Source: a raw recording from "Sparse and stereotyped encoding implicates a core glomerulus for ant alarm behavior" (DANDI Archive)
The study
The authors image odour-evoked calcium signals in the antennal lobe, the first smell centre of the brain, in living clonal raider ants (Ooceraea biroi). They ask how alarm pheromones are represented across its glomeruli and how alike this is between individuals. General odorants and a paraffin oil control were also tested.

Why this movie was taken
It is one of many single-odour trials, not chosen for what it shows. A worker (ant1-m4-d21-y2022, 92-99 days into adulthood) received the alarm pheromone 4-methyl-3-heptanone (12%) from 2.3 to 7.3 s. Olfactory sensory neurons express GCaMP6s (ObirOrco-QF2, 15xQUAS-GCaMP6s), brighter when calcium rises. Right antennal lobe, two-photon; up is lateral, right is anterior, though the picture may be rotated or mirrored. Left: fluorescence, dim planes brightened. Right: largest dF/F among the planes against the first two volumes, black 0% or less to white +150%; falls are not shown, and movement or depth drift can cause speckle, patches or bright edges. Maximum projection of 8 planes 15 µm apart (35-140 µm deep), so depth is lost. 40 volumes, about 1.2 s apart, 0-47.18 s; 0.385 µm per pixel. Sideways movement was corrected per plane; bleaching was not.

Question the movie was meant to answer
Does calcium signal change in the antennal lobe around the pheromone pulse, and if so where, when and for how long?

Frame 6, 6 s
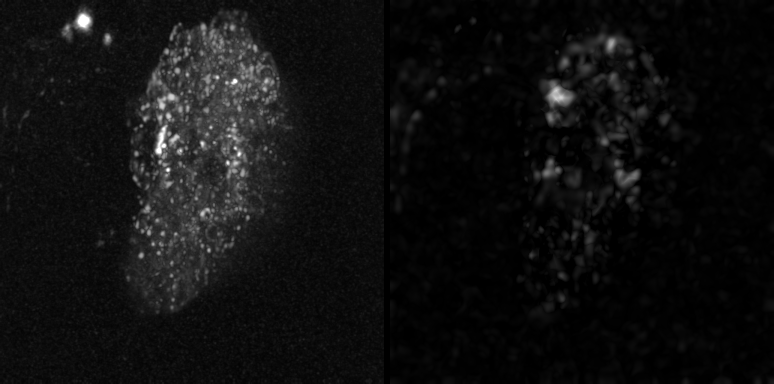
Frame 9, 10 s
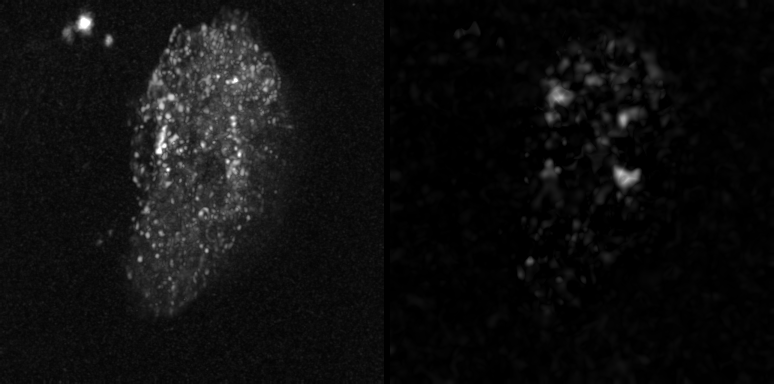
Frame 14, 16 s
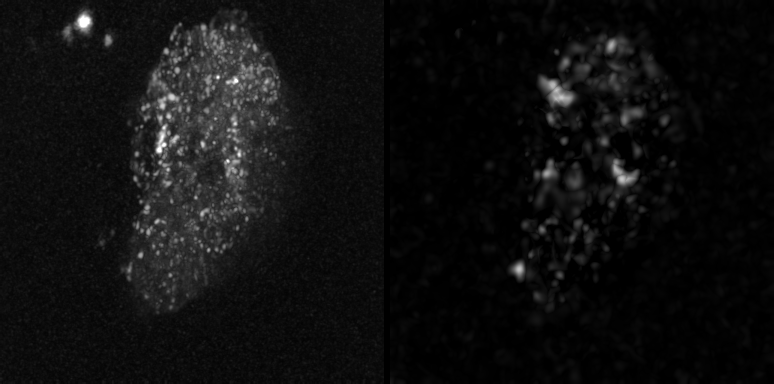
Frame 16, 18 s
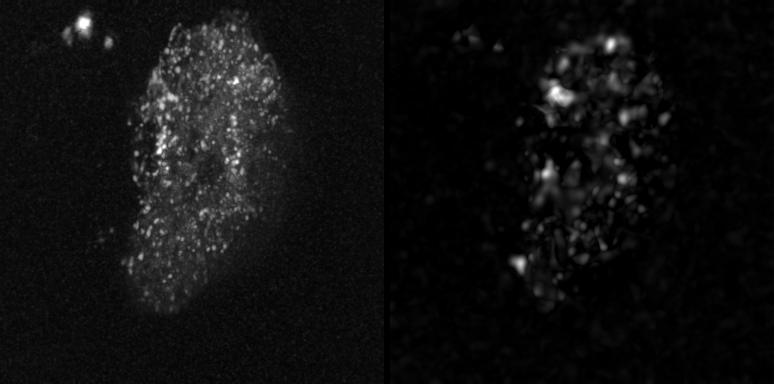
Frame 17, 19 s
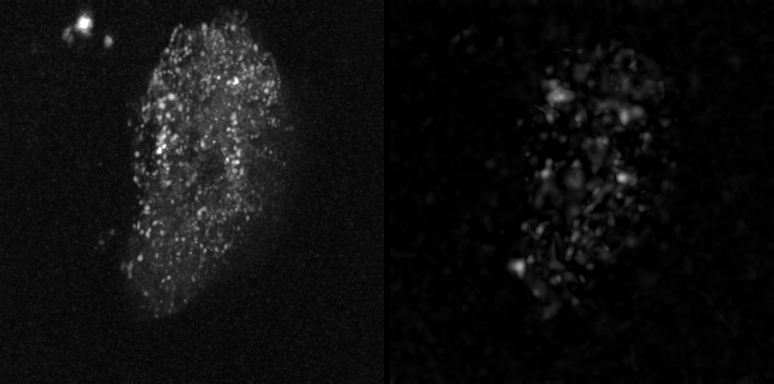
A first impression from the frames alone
One anterior site shows a smooth, slow odour response that peaks after the pheromone pulse closes. Seen: the V is absent or very faint through 5 s and appears at 6 s (about 40% dF/F). It climbs at each volume to about 70% at 10-11 s, stays bright at 12 s when the posterior sites collapse, falls to about half by 19-21 s, and is only small spots by 24 s. Established: GCaMP6s decay after firing stops usually takes a few seconds, so it does not easily explain a peak 2-4 s after closure followed by about 10 s of half-decline. Inference: sensory input to this glomerulus, or tight group, probably outlasts the pulse. Lingering vapour, slow unbinding, sustained firing or weak presynaptic inhibition could cause this. A signal that outlasts the cue could keep the ant alerted, but no behaviour was recorded.

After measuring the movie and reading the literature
Ant pheromone response peaks after the valve closes
In one living ant's smell centre, a spot that responds to an alarm pheromone was brightest 2-4 seconds after the odour valve closed and faded over more than 10 seconds, in 2 of 2 trials; whether lingering vapour or the nerve cells cause this was not tested.

In one clonal raider ant, an anterior patch of the antennal lobe brightens late and fades slowly after 4-methyl-3-heptanone. What causes this is untested: there was no vapour measurement, no paraffin oil movie and no recording of receptor firing.

The first reader's description holds. The patch is near baseline at 4.8 s, at 42% at 6.0 s, peaks at 74% at 9.7-10.9 s, after the valve closes at 7.3 s, is at half its peak at 19.4 s and near baseline after 42 s. A repeat trial gives 97% at 9.7 s at the same place. With masks exchanged between trials, so that neither is chosen on its own peak, both still peak after closure: 2 of 2 trials. With 6-methyl-5-hepten-2-one the place is silent in 1 of 1 trial.

Several measurements limit this. In the main movie the ring-corrected raw panel peaks at 15.7 s instead. Subtracting the surroundings lowers the remaining signal at 19.4 s to 41% of peak. Another site in the same movie peaks at the same time, and the posterior collapse at 12 s is part of a recurring flicker. Taking the maximum over planes could merge neighbours and lengthen the tail.

Does input outlast the pulse? A 5 s pulse fitted to the patch starts at 4.0-4.5 s, which accounts for much of the late peak, but it needs a decay of 10-16 s. Measured against an 8 s decay, 7 of 10 sites in 4 of 6 movies and 3 of 4 ants have a longer tail; both sites in rec_16002858 and one in the main movie do not. Sites other than the patch were picked from late frames, so these counts favour late responders. Nor do sites start together: some respond by 3.6-4.8 s, though these flicker. A single shared delay is therefore too simple.

Lingering vapour plus a slow sensor remains my preferred account, at about 60%. Odour passes through a vial, valves and manifold, and in moths tubing adsorption created false sustained responses. Prolonged neural responses are also known in flies and get 25%.

The source paper could not be read. The nearest paper opened, PMC11265976, uses the same species, sensor and odour, takes its peak from frames 9-14, after closure at this rate, and its Figure 3 caption describes time series that include earlier 90-day-old ants. The late, long shape is probably plotted already. What remains new is one site's measured time course in one ant. Vapour measurement and paraffin oil trials would decide whether any of the tail is neural.

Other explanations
1. Prolonged receptor-neuron firing or slow ligand unbinding (25%). For: sites in one trial differ in onset and decay; receptor- and odorant-specific prolonged firing exists in flies (PMC4735300). Against: no vapour measurement; the tail is not confined to one site. Missing test: sensillum recording with a photoionization detector.
2. Movement, depth drift or projection distorting the tail (8%). For: flicker, falling image similarity, raw-panel peak at 15.7 s in one trial, part of the tail removed by ring subtraction. Against, as the whole cause: repeat trial with exchanged masks, silent other ketone, return to baseline.
3. Slow presynaptic calcium clearance or weak GABA inhibition (5%). For: such inhibition sharpens post-pulse signals in flies (PMC4994068). Not tested here.
4. GCaMP6s alone after a square pulse (2%). It would need a decay of 10-16 s, while the 6-methyl-5-hepten-2-one site in the same ant falls to 16% around 19.4 s (a flickering site).

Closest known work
Nearest: PMC11265976 (opened). Same species, sensor, odour and method; plots glomerular time series; peak window frames 9-14; reports that 3-hexanone responses in PGb decline more slowly in old ants. Differs: 3 and 48% odour; the late peak for 4-methyl-3-heptanone is not discussed in the passages read. Left as new: only the measured single-site time course at 12% in one ant (2 trials), with silence to 6-methyl-5-hepten-2-one (1 trial).
PMC11449909 (opened): moth receptor neurons; concludes that earlier sustained pheromone responses were an artefact of odour adsorbing to tubing, though some sustained activity remained. Spikes, moth pheromone.
PMC5960692 (opened): fly receptor-neuron axon calcium with near-rectangular pulses; median 27% of glomeruli 'prolonged'. General odorants.
PMC4735300 (opened): prolonged tonic firing specific to odorant and receptor in flies.
PMC4994068 (opened): sustained post-pulse firing at high intensity in flies, sharpened by presynaptic GABA; lingering odour versus intracellular cascades left open.
PMC6581506 (opened): fly axonal calcium sustained over long stimulation; kinetics differ among glomeruli.

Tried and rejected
- Sensor decay alone up to 8 s with square pulses from 2.3, 3 or 4.8 s: does not reach the tail at 7 of 10 sites, but is about enough at the other 3.
- My earlier claim that a delayed pulse fully explains the late peak: weakened, because sites do not start together.
- Selection bias: sites were found in frames around 7-13 s, which favours late responders. Exchanged masks removed this for the V only; counts for other sites keep the bias.
- Two flickering sites, (94,168) and its repeat counterpart, were left out of the 10 because a box fits them badly (rmse 23-50); the 6-methyl-5-hepten-2-one site was left out as another odour.
- The raw panel agrees poorly with dF/F at 16002858 (182,212), with a ring-corrected peak at 18.1 s.
- Projection: the maximum over 8 of 33 planes could merge glomeruli at different depths (the V's tip stays higher after 16 s), and hiding falls and taking a maximum biases late values upward. It could therefore lengthen the tail or make the V shape; it does not readily produce the same late peak in both trials and none with the other ketone. No averaging in time or excerpting: all 40 volumes are used.
- Deconvolution (tau 2 or 4 s): too noisy to use. One script crashed on an empty mask and was rerun.

